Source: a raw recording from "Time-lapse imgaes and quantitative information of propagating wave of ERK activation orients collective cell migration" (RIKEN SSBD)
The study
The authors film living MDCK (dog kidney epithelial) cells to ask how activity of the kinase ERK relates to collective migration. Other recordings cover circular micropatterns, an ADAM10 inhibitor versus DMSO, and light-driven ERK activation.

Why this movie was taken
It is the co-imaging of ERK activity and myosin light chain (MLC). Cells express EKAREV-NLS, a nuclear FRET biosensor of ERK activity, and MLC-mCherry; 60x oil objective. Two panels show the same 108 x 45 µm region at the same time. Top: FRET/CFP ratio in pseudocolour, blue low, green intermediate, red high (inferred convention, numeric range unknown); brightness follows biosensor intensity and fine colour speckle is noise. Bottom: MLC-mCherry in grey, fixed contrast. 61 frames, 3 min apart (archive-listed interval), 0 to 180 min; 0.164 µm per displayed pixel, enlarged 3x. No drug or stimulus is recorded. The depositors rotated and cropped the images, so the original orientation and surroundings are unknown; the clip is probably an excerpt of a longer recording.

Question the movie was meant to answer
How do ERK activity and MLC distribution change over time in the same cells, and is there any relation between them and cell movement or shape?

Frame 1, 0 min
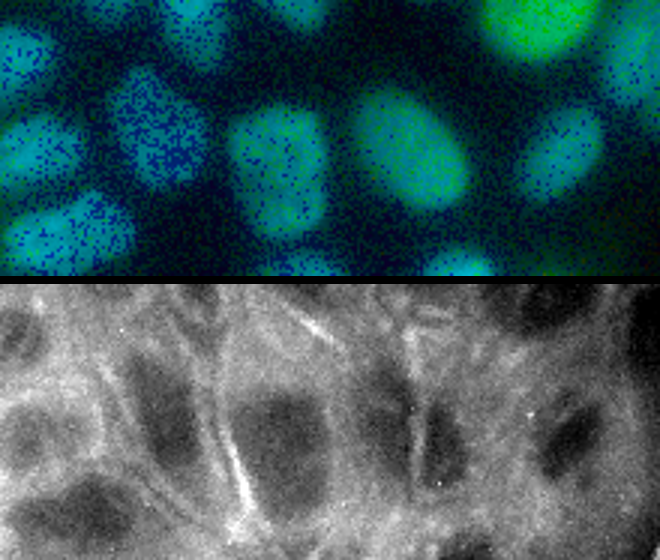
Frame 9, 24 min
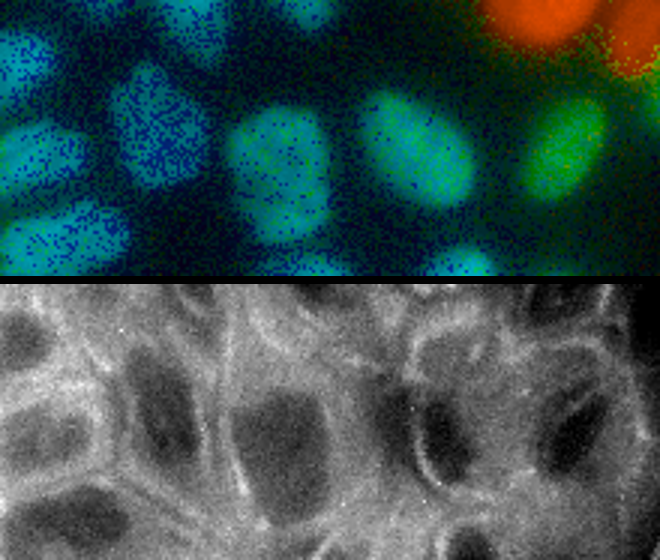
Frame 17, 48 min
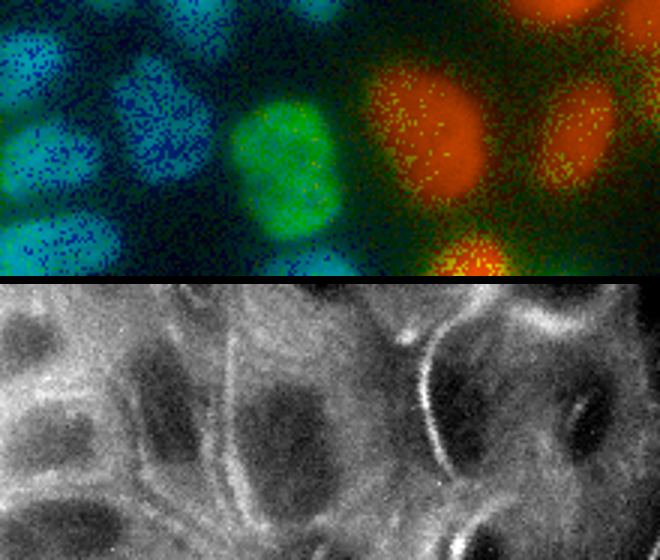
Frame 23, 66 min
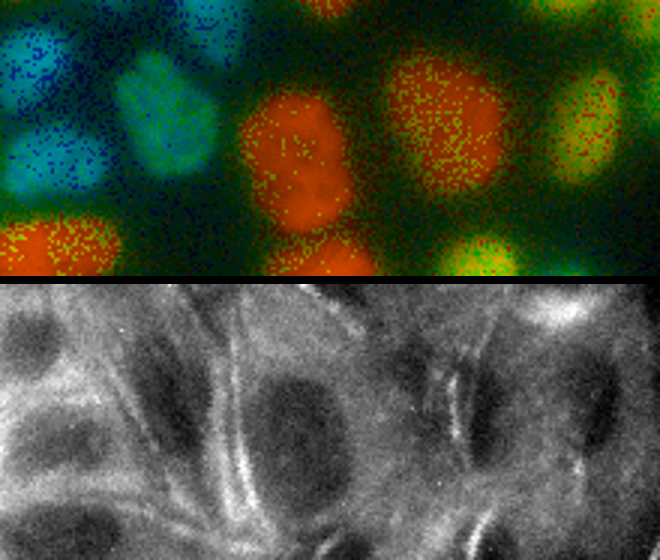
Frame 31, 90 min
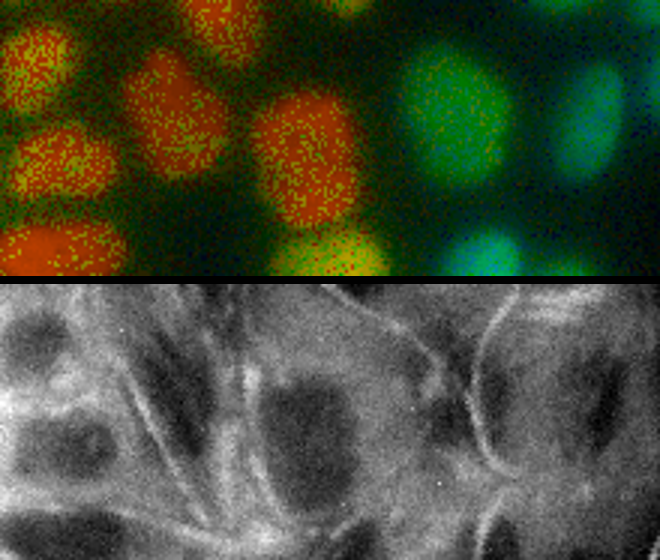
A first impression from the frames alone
One border rebuilds its myosin cable repeatedly, faster than the ERK wave recurs. Seen: this border carries a bright cable at 0 min that fades by about 24. It thickens again from about 39–45, is a strong pair at 60–66, loosens at about 81–87, and condenses with a bright node at 93–126. It sharpens once more at about 144–153 and again at 174–180. The same cell shows a single ERK pulse (about 48–111 min). Inference: the border may have its own assembly and disassembly cycle of roughly 30–60 min, for example tension-driven RhoA pulses, which the ERK wave modulates but does not set. This could explain why ERK and MLC correlate only loosely. The 0 min cable could also be left over from an earlier, unrecorded wave.

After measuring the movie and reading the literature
One cell border rebuilds its myosin cable piecemeal
Along one cell border the myosin cable fades and re-forms at least twice in three hours while the cell shows one pulse of the signalling kinase ERK, but different stretches brighten at different times, no regular rhythm can be shown, and a link to the ERK wave is suggested, not proven.

First, what could not be tested: no drug, no RhoA or membrane marker, no z-stack, and no other movie with myosin. The causes proposed here are therefore untested.

The border between the lobed-nucleus cell and its down-wave neighbour does lose and regain a myosin cable. In a strip moving with the border, contrast falls from 13.5 to about 8-9, peaks at 63 and 117 min, and shows a weak third peak near 147. Sham lines stay near 2. The rise claimed at 174-180 is confined to the middle third. That is two clear rebuilds, one weak, in one border.

The cable does not cycle as one unit. With the border rescaled to its node, the stretch near the node peaks at 117 and 144, the middle at 63 and 150, the far end at 63 and 96; the stretches are weakly correlated. One earlier peak of mine, at 81 min, was the bright node sliding into a fixed window and is withdrawn. No 30-60 min period stands out, and a randomly wandering trace gives as many peaks. The first reader's cycle is therefore not supported.

A link to the ERK wave is possible but weaker than it first looks. In 3 of 6 border regions the largest peak falls within 36 min of ERK onset in a neighbouring cell; the focal border passes or fails by measure, one region has no certain cell, one fails. By chance 3 of 6 has a probability near 0.12, and the window was set afterwards. Later focal peaks have no new ERK onset in the lobed cell, and the middle third brightens slightly before it. Four of 6 regions show more than one peak, so repeated rebuilding is not special to this border.

Could the raw data handling have made this? Possibly in part. The panel is a cropped, rotated excerpt with fixed contrast, and the record does not say whether it is one plane or a projection. Sharpness drifts, and correlates with border contrast over the whole clip (0.43-0.49), though hardly over 12-min changes. The neighbour's nuclear shadow grows by about a third. Averaging along the border hides the segments; fixed windows created one false peak. Three-minute sampling misses faster pulses, and the excerpt hides the origin of the 0 min cable.

ERK recurs at about 141 min in a sister movie, so rebuilding is faster than wave recurrence, as claimed, but that is not a clock. The source paper was unread; a review credits it with wave-linked myosin activation. Fluctuating junctions are known elsewhere. What may be new is segmental rebuilding in one border, a modest case.

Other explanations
(1) Intrinsic 30-60 min cycle of this border (first reader), about 8%. For: whole-border gaps of 54 and 30 min, shorter than ERK recurrence. Against: no significant period, a peak number expected from an AR(1) signal, and asynchronous segments. Tension-driven RhoA is untested.

(2) Focus or local height change, about 20% as main cause. For: whole-field sharpness drifts about 1.5-fold; the upper third follows left-field sharpness (r=0.76) and the whole border follows left and right sharpness (0.49, 0.43) and runs opposite to FRET nuclear-edge sharpness (-0.48); the neighbour's MLC nuclear shadow grows from 599 to about 807 px and its depth changes; cables lie over nuclei. Against: over 12-min differences the whole-border correlations are -0.26 to 0.10; the lobed cell's shadow stays 901-972 px from 27 min on (874-919 before); borders peak at different times. Cable contrast itself feeds the sharpness measure.

(3) Two cells' staggered ERK pulses, about 10% as main cause. For: two strands; onsets about 20 min apart. Against: both strands peak at 60-63, before the neighbour turns on.

(4) Geometry: a shrinking border bunches existing myosin into a node, about 12% as main cause and probably part of the picture. The node is seen moving down at 72-93 min. Border length and total myosin were not separated.

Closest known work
Nearest paper opened: PMC9573968 (excerpts), a review of Aoki 2017 and Hino 2020: ERK wave, then myosin II/ROCK and contraction. Same: myosin changes with the wave. What is left: repeated, segment-by-segment rebuilding of one border, not mentioned in the passages read.

PMC5703647 (opened, excerpts): stochastic junction fluctuations partly regulated by junctional myosin, fly notum. Same: irregular border dynamics. Differs: no ERK, fly, 30 s imaging.

PMC3142163 (opened, excerpts): E-cadherin junctions in MCF7 translate and oscillate, under myosin IIA/IIB control. Differs: position, not myosin cable intensity; no ERK.

PMC9209458 (opened, excerpts): junctional MRLC splits into two cables in Pak3-depleted fly epithelium. Same: paired-cable look. Differs: mutant fly.

PMC12395394 (opened, excerpts): model of ERK-inspired excitable junctions. Differs: theory; activation followed by a refractory state.

PMC7935486 (opened, excerpts): ERK waves and contraction in cochlea; no border cables in the passages read.

PMC5362241 (not opened, abstract opening only): model of junctional RhoA zones.

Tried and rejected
30-60 min periodicity: none. Repeated frames, saturation, stage jumps: excluded as causes. Whole-field focus jump at 90-93 min: excluded. My own fixed-window upper peak at 81 min: rejected as node movement. My first-pass claim that the largest rebuild follows the wave: narrowed, because the measure matters (63 or 117) and one border fails. Left-valley contrast: whole-border peaks 57, 117, 144, but upper and middle thirds correlate at -0.48. The 0 min cable as the same phase of a wave about 135 min earlier (far nucleus on at about 24 and 159): lower cable 22 at 0 min but 7.7 at 135, so not a simple repeat. The diagonal-border path drifted to its corridor edge; the region measure, which needs no path, also gives 105. Checks failed and were rerun.

